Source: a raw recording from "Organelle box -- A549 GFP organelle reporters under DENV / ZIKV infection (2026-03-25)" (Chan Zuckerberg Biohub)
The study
Live A549 human lung adenocarcinoma cells, each well carrying one GFP-tagged organelle marker, were imaged in 3D every 6 h on a spinning-disk confocal, either uninfected or in wells given dengue or Zika virus. The collection allows organelle markers and label-free views to be compared across these conditions.

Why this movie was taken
It is one of 9 G3BP1 fields from the dengue well (C5), not chosen for what it shows; there are also 9 Zika fields and 17 uninfected fields. Left: GFP-tagged G3BP1, a marker for stress granules, as a maximum projection that may not span the whole cell depth (gamma 0.7, fixed contrast; the brightest parts can saturate). Right: label-free phase of the same field, one plane. 0.353 µm per pixel. Only 4 frames, at 0, 6, 12 and 18 h after the first; filming began a few hours after virus was added, dose not given. No channel reports which cells are infected. Cells can move, divide or detach unseen between frames. No correction for bleaching, drift or focus was added. Fields of one well may overlap and are not independent replicates.

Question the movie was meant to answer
Do the distribution and brightness of G3BP1, and the shape and number of the cells, change over 18 h in a well given dengue virus, and if so in which cells and when?

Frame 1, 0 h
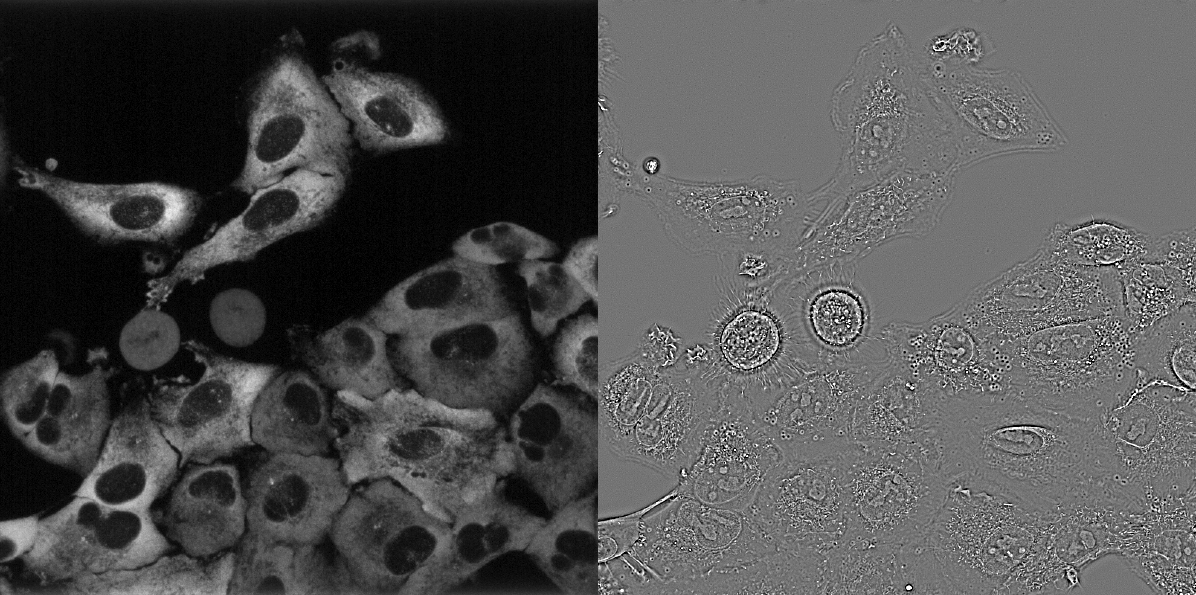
These A549 lung epithelial cells carry GFP on G3BP1, an RNA-binding protein that in unstressed cells stays dispersed in the cytoplasm. In other work, when eIF2α phosphorylation stalls translation, mRNAs released from ribosomes bind G3BP1 and drive it to condense into stress granules. Dengue exposes double-stranded RNA that can trigger this through PKR, yet flaviviruses often suppress granule assembly, and dengue RNA can bind G3BP1 itself. The movie therefore asks whether G3BP1 condenses, changes level or stays dispersed, and whether cells are lost.

A few hours after virus addition, G3BP1 is almost entirely dispersed: it fills the cytoplasm and leaves nuclei dark, with only a few faint specks and no array of bright granules. Its level differs between neighbours, probably reflecting unequal expression and cell thickness. Several cells in the crowded island have lobed or multiple nuclei, which cannot be assigned to virus from one frame.

Two rounded cells are in mitosis, not dying: G3BP1 fills each sphere because the nuclear envelope has broken down, a dark central bar marks chromosomes near metaphase, and phase shows retraction fibres still tethering at least one of them. The population is thus attached and dividing, though nothing here shows which cells are infected.

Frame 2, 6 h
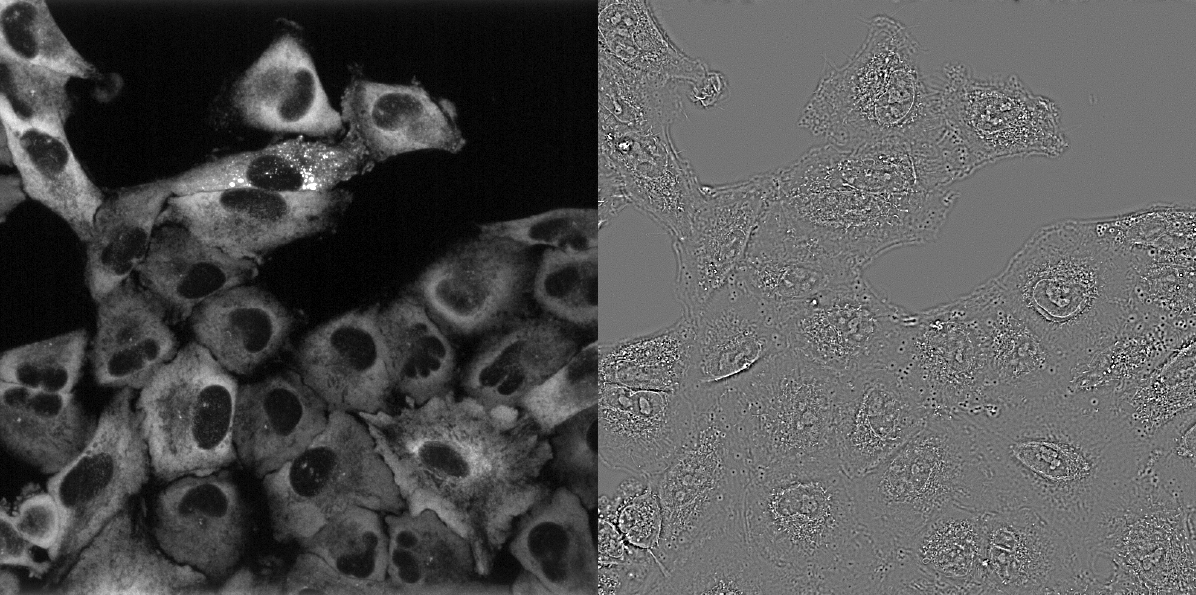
One cell has now condensed much of its G3BP1 into granules while its neighbours keep theirs dispersed. Dozens of bright, rounded bodies, from tiny dots to about 2 µm, crowd one side of its nucleus, with a few on the other side. The cytoplasm between the crowded granules is dimmer than at the cell's other end, as expected if the dispersed pool is feeding them, though a thinner edge would also dim it. Their size and uneven spread look like stress granules, probably reflecting stalled translation in that cell. The adjoining cell, similarly bright, has none, so expression level alone is a poor explanation. Infection sensed through PKR is possible, but so is unrelated stress, and the 6 h gap could miss granules that formed and dissolved elsewhere.

The population is not visibly being lost. The two metaphase cells are gone, and flat interphase cells, probably including their daughters, occupy that area. Together with cells spreading or migrating in, they now link the island to the upper cells. The lobed nuclei were already there at 0 h and persist without granules.

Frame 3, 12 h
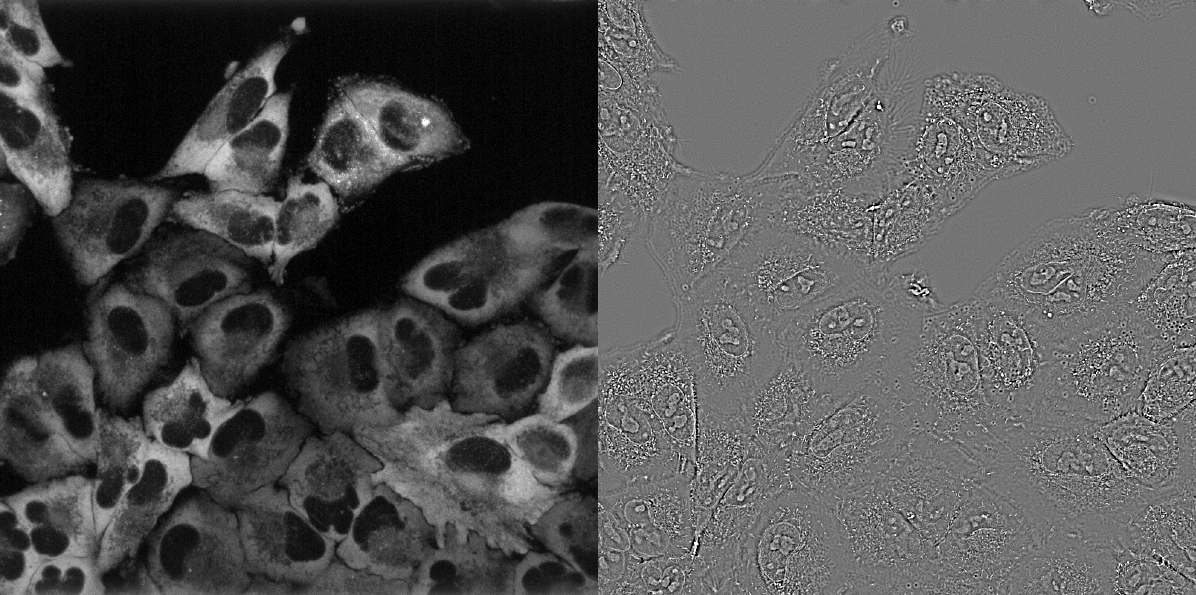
The stress response seen at 6 h was not sustained in this field: by 12 h no cell holds a dense array of bright G3BP1 granules. The upper cells have rearranged, but the outermost one still lies where an outer cell without granules lay at 6 h. It now has a single bright body 2 to 3 µm wide beside its nucleus, so that body is probably a new condensate rather than a remnant. The cell pressed against it, with fine faint cytoplasmic specks and a ragged, blebbed rim like the granule-bearing cell's, is the better candidate for that cell. If so, most granules dissolved, returning G3BP1 to the cytoplasm, which would fit translation restarting; sparse, oscillating granules have been reported in dengue-infected liver-derived cells (PMC5225315). Loss or division of the cell unseen is also possible. Neither outcome shows that dengue suppressed the granules. Uninfected cells can also carry one or two smaller compact specks, so a lone body is weaker evidence of stress than an array.

Elsewhere G3BP1 stays dispersed, with no clear population-wide change in level. Four upper cells have become about six, several as closely matched pairs, so division is likely, though migration could contribute. A small refractile fragment lies by the island, but there is no widespread rounding or detachment.

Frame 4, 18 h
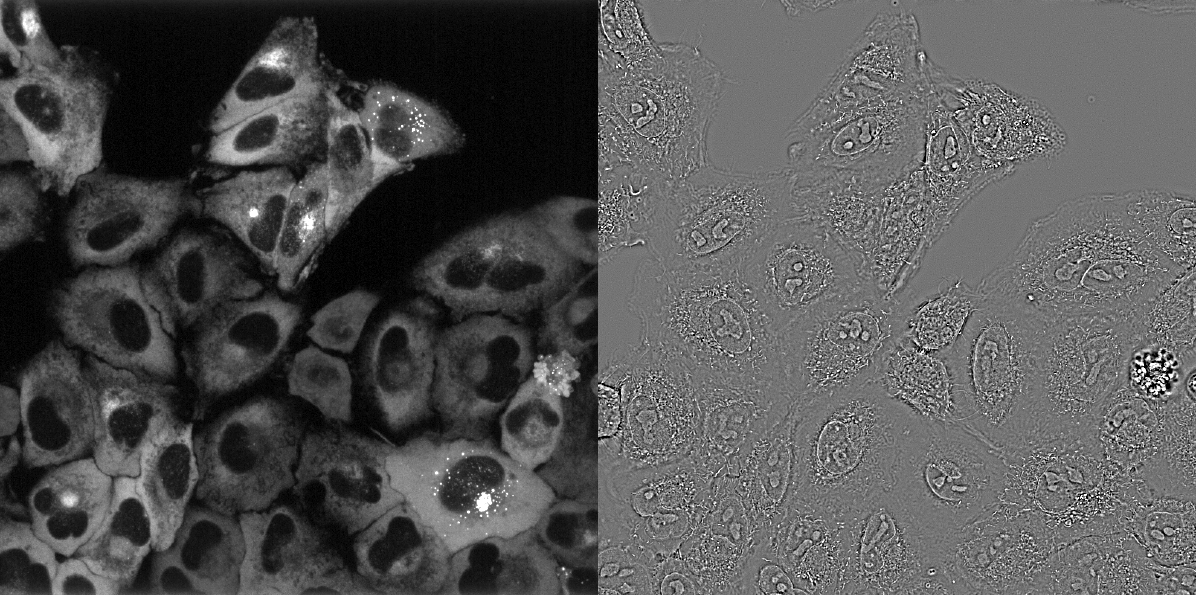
G3BP1 condensation has returned and spread: at least five cells, in separate parts of the field, now hold bright bodies, against one granule-rich cell at 6 h. The outer cell of the upper group, probably the one with the single body at 12 h, has two dozen or more discrete granules around and over its nucleus. Toward the island, a pair whose G3BP1 was dispersed at 12 h now has one compact body in one cell and a perinuclear cluster in the other. A bright island cell combines an aggregate nearly 6 µm wide with scattered granules, and a cell cut by the field margin has a few. In at least three more cells G3BP1 has gathered into a dense patch 4 to 6 µm wide against or between nuclear lobes, possibly near ER where dengue replicates. Fainter hazes in others could be just thicker cytoplasm.

Later onset in scattered cells fits asynchronous infection triggering PKR: in dengue-infected A549 cells, PKR-dependent eIF2α phosphorylation appears after 12 h and peaks near 24 h (PMC10653888). Three uninfected fields showed no granule array at any time point, while two other fields of the dengue well had several, supporting but not proving a viral cause. Most neighbours remain dispersed.

One rounded cell is blebbing into refractile lobes, probably apoptosis of unknown cause. Two small, matched cells look like recent daughters, so division continues alongside limited death.

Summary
G3BP1 is an RNA-binding protein that stays dispersed in the cytoplasm until stalled translation releases mRNAs, which can drive it to condense into stress granules. At 0 h nearly every A549 cell kept G3BP1 dispersed, apart from faint specks, and two cells were in metaphase. At 6 h one upper cell had dozens of granules up to about 2 µm, while its similarly bright neighbour had none. By 12 h no cell held a dense array; that cell was probably the finely speckled one, so its granules may have dissolved, while the outer cell beside it had gained a single bright body. At 18 h at least five cells in separate places had distinct bodies, and at least three more had dense patches beside the nucleus. Condensation was thus uneven, probably transient in its first cell, and most widespread at the end. The cells continued to move and probably divide, and the island stayed attached. One cell, probably apoptotic, was blebbing at 18 h.

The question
Largely answered for G3BP1, not for cause. G3BP1 distribution changes in a minority of cells: one granule-rich cell at 6 h, a single-body cell at 12 h, and at least five with bodies at 18 h. Most cells keep it dispersed, and the typical brightness stays flat. Cell shapes change mainly through spreading, movement and probable division; lobed nuclei were present at 0 h and are also common in uninfected fields. Cell number in view rises, from roughly 27 to 40 including cells at the margins, by division and entry, with one probable death. Three uninfected fields showed no granule arrays at any time, only small lone specks, whereas two other dengue fields had several granule-rich cells at 18 h, and at least one at 12 h. The pause at 12 h is therefore not shared by the whole well. This links condensation to the dengue well, but infected cells are unmarked and the fields come from one infected well, so dengue is the likely rather than proven cause.

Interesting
1. Condensates take two forms at 18 h: scattered discrete granules, and compact bodies or dense patches, some in clefts of lobed nuclei. The patches could be G3BP1 near dengue replication sites or merged granules. The small granules could be stress granules or RNase L-dependent bodies, which A549 cells form in response to double-stranded RNA (PMC7008361). Low confidence. Test by staining for double-stranded RNA, NS3, TIA-1 and a centrosome marker, and with RNase L-knockout cells; cycloheximide should dissolve true stress granules.

2. The granule-rich island cell at 18 h has a smooth outline and even cytoplasm where a ragged, mottled cell lay from 0 to 12 h. They are probably the same cell, so edge activity may fall and cytoplasm become more uniform as G3BP1 condenses. In another dengue field, a large cell's cytoplasm also became somewhat more even as granules appeared. Low to moderate confidence. Test with 10-minute imaging and an actin marker.

3. The neighbouring pair at 18 h both condense G3BP1, though in different forms. They might be sisters sharing an infection, or neighbours infected by local spread; chance is possible. Low confidence. Test with lineage tracking, a live infection reporter and PKR-knockout cells, with uninfected controls.

